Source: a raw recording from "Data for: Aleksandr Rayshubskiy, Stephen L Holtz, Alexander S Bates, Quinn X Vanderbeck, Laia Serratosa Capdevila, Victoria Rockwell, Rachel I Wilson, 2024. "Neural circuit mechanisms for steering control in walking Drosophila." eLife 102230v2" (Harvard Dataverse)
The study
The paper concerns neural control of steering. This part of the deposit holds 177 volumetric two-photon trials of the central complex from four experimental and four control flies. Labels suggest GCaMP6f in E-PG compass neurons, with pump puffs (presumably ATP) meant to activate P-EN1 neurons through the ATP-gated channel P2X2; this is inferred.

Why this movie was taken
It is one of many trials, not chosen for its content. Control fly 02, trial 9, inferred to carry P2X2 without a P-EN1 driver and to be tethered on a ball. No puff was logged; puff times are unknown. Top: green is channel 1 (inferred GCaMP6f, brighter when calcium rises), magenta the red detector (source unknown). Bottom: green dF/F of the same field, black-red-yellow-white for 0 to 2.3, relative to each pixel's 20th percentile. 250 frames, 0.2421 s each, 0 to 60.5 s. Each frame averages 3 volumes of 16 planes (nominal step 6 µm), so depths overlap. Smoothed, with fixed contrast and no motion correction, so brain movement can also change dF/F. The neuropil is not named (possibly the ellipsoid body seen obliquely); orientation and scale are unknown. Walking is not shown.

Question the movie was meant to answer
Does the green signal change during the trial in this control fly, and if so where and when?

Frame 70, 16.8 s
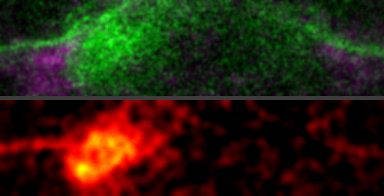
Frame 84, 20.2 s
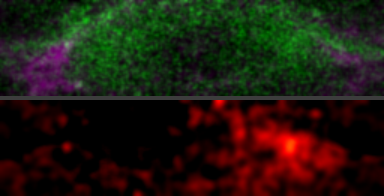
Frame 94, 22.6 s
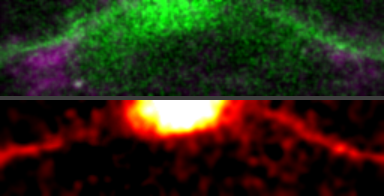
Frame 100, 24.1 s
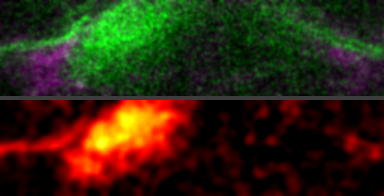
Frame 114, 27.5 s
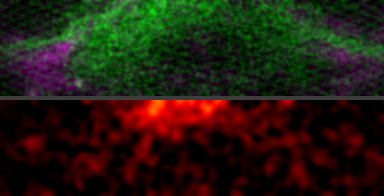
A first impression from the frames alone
The two lateral processes follow different bump sectors, and neither follows the shoulder. Seen: with the bump on the shoulder (5.1, 20.7, 44.7, 53.5 s) both processes stay dim, including the one beside the active shoulder. With the bump on the flank (17.3, 46.7, 55.2 s) the flank-side process is bright and the opposite one weak. With the bump broadly on the crown at 22.4-22.6 s both are bright; at 39.6 and 50.1 s the flank-side one dominates. Red-detector landmarks barely move in these stages. If the processes simply reported nearby arbors, the shoulder-side process should rise with the shoulder. Known: neighbouring E-PG wedges send axons toward both bridge halves and the galls. Inference: each process may carry axons from a restricted set of sectors, or belong to another labelled cell type with its own heading tuning.

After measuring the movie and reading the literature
Compass-cell side tracts contain strands with different headings
In one fly's brain compass, the thin fibre bundle on each side of the ring holds neighbouring strands that light up for different positions of the activity bump (3 of 4 recordings), while each bundle as a whole favours the left part of the ring.

In the fly's compass network one bump of activity travels round the ellipsoid body. Here most of the visible ring is an arch, with a thin bundle leaving it on each side. The first reader proposed that the two bundles carry different sectors and that neither follows the right shoulder.

What could not be tested comes first. No fibre was traced, the lower ring is out of field, and depths are averaged. So the cells and the cause are inferred, and the strand result rests on one fly.

Measured outside the arch with motion correction and background removal, the left bundle follows left-flank bumps in 4 of 4 trials, better than total arch brightness does (R2 0.80 against 0.47 in the main movie). The right bundle favours the opposite flank over its own neighbour in 4 of 4 trials by estimate, but in 3 of 4 by interval; the main movie is the exception. So nearby arbors alone do not set these signals.

Two parts of the reading fail. The right bundle does rise with shoulder bumps, weakly, in 4 of 4 trials. And as wholes both bundles favour the left and correlate with each other (0.46-0.67).

A better description is parallel strands: an upper one follows left-flank bumps and one 4-6 pixels lower follows crown bumps. This holds on both sides in 3 of 4 trials (p=0.002), with motion regressors, with strand positions re-picked in every shuffle, and without a matching red pattern. Trial 19 fails. It has almost no large crown bump, but its profile also fits motion. In fly 17 the split is borderline in 2 of 3 tract segments, absent in the third, and the strands are in reverse order. Fly 23 could not be tested.

Could processing make this? Averaging depths can merge fibres and hide which plane they lie in; it should not readily create sector-specific strands, but depth movement remains possible. One-sided background subtraction and the cropped ring may bias coefficient sizes.

The likeliest cause is E-PG axons in sector-sorted strands heading for the gall. The nearest opened paper (PMC9477501) describes E-PG axons sorted by wedge to dorsal or ventral gall. What is left as new is live activity from such strands. Whether the strands are those two sets is open: the four-peak test was unspecific or unreliable. The left dominance of whole bundles is unexplained.

The passages read in the source paper do not measure these bundles. The next test is to separate strands in raw planes across all trials and flies.

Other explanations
(1) Tract signal is total arch activity. Left tract: total-only R2 0.47, 0.48, 0.70, 0.53 against 0.80, 0.76, 0.78, 0.82. Right: 0.48, 0.26, 0.46, 0.40 against 0.57, 0.36, 0.50, 0.56 (the sector model has two more parameters). Rejected for the left tract, weaker for the right. About 5%.
(2) Motion or focus shifts one fibre during bumps. For: measured left-tract displacement correlates with the left bump (r -0.45 to -0.57 in 4 of 4) and, in the main movie, with the crown (0.52, 0.43), though two fibres lighting in turn would give the same. Against: crown coefficient reaches no lower than -0.02 in the three positive trials, a shifted copy explains only R2 0.17-0.46 of the crown profile there, and the split survives shift regressors; red shows no such pattern (call 38B). In trial 19 the shifted copy does explain the crown profile (R2 0.95, 0.88), so that trial fits motion as well. Depth motion cannot be excluded. About 10%.
(3) Halo from the arch. Ridges lie well outside the arch, and the right tract does not favour its near shoulder. About 2%.
(4) Another labelled cell type, such as EL or ER6 neurons, which reach the gall or its surround. Not separated here. About 13%.
(5) Uneven 60D05 expression. Compatible with the main explanation; the raw right arch is dimmer in this fly.

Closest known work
Nearest: PMC9477501 (Hulse 2021, opened in part): all EPG neurons arborise in the gall; by EB wedge they go to its dorsal or ventral compartment, so each compartment holds four tiles 90 degrees apart; functional significance 'currently unknown'; credits Wolff 2015. Same: E-PG axons sorted by wedge at the gall. Left as new: calcium signals from parallel strands of the lateral tract, in an intact fly, split by bump sector. Differs: the published sorting is odd/even; the one measured here is left versus crown.
PMC5440168 (Turner-Evans 2017, opened by keyword): E-PG bump, and E-PG calcium imaged in the gall in dissected brains on P-EN stimulation; its legend says gall arborisations show no stereotyped pattern. No heading tuning of tracts in the passages read.
PMC6386519 (Sullivan 2019, opened by keyword): columnar cells come from four lineages per side (DM1 medial to DM4 lateral bridge glomeruli), a possible developmental basis for sorted bundles.
PMC6278638 and PMC6283239, opened by keyword: anatomy only. Wolff 2015 was not opened.

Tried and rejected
Whole-tract ROIs hid the strands. Total-activity model rejected for the left tract. Motion, shifted-copy and red-channel checks. Four-peak tuning, three geometries, not established. Same-strand agreement across the midline holds in only part: main 0.64, 0.73 against 0.00, 0.22 for two strands on one side; trial 16 0.51, 0.49 against 0.10, 0.36; but trial 15 lower strands 0.41 against 0.13, 0.44 and trial 19 lower 0.20 against 0.00, 0.33. Fly 17 tested and borderline, with reversed order (call 38C). In trial 19's left tract the red channel gave a crown coefficient of -0.131, so its crown estimates are unreliable (call 38B). My earlier statement of a 2-5 fold left preference was too narrow and is corrected. Fly 03 not opened. A last search on odd/even gall imaging returned nothing relevant.

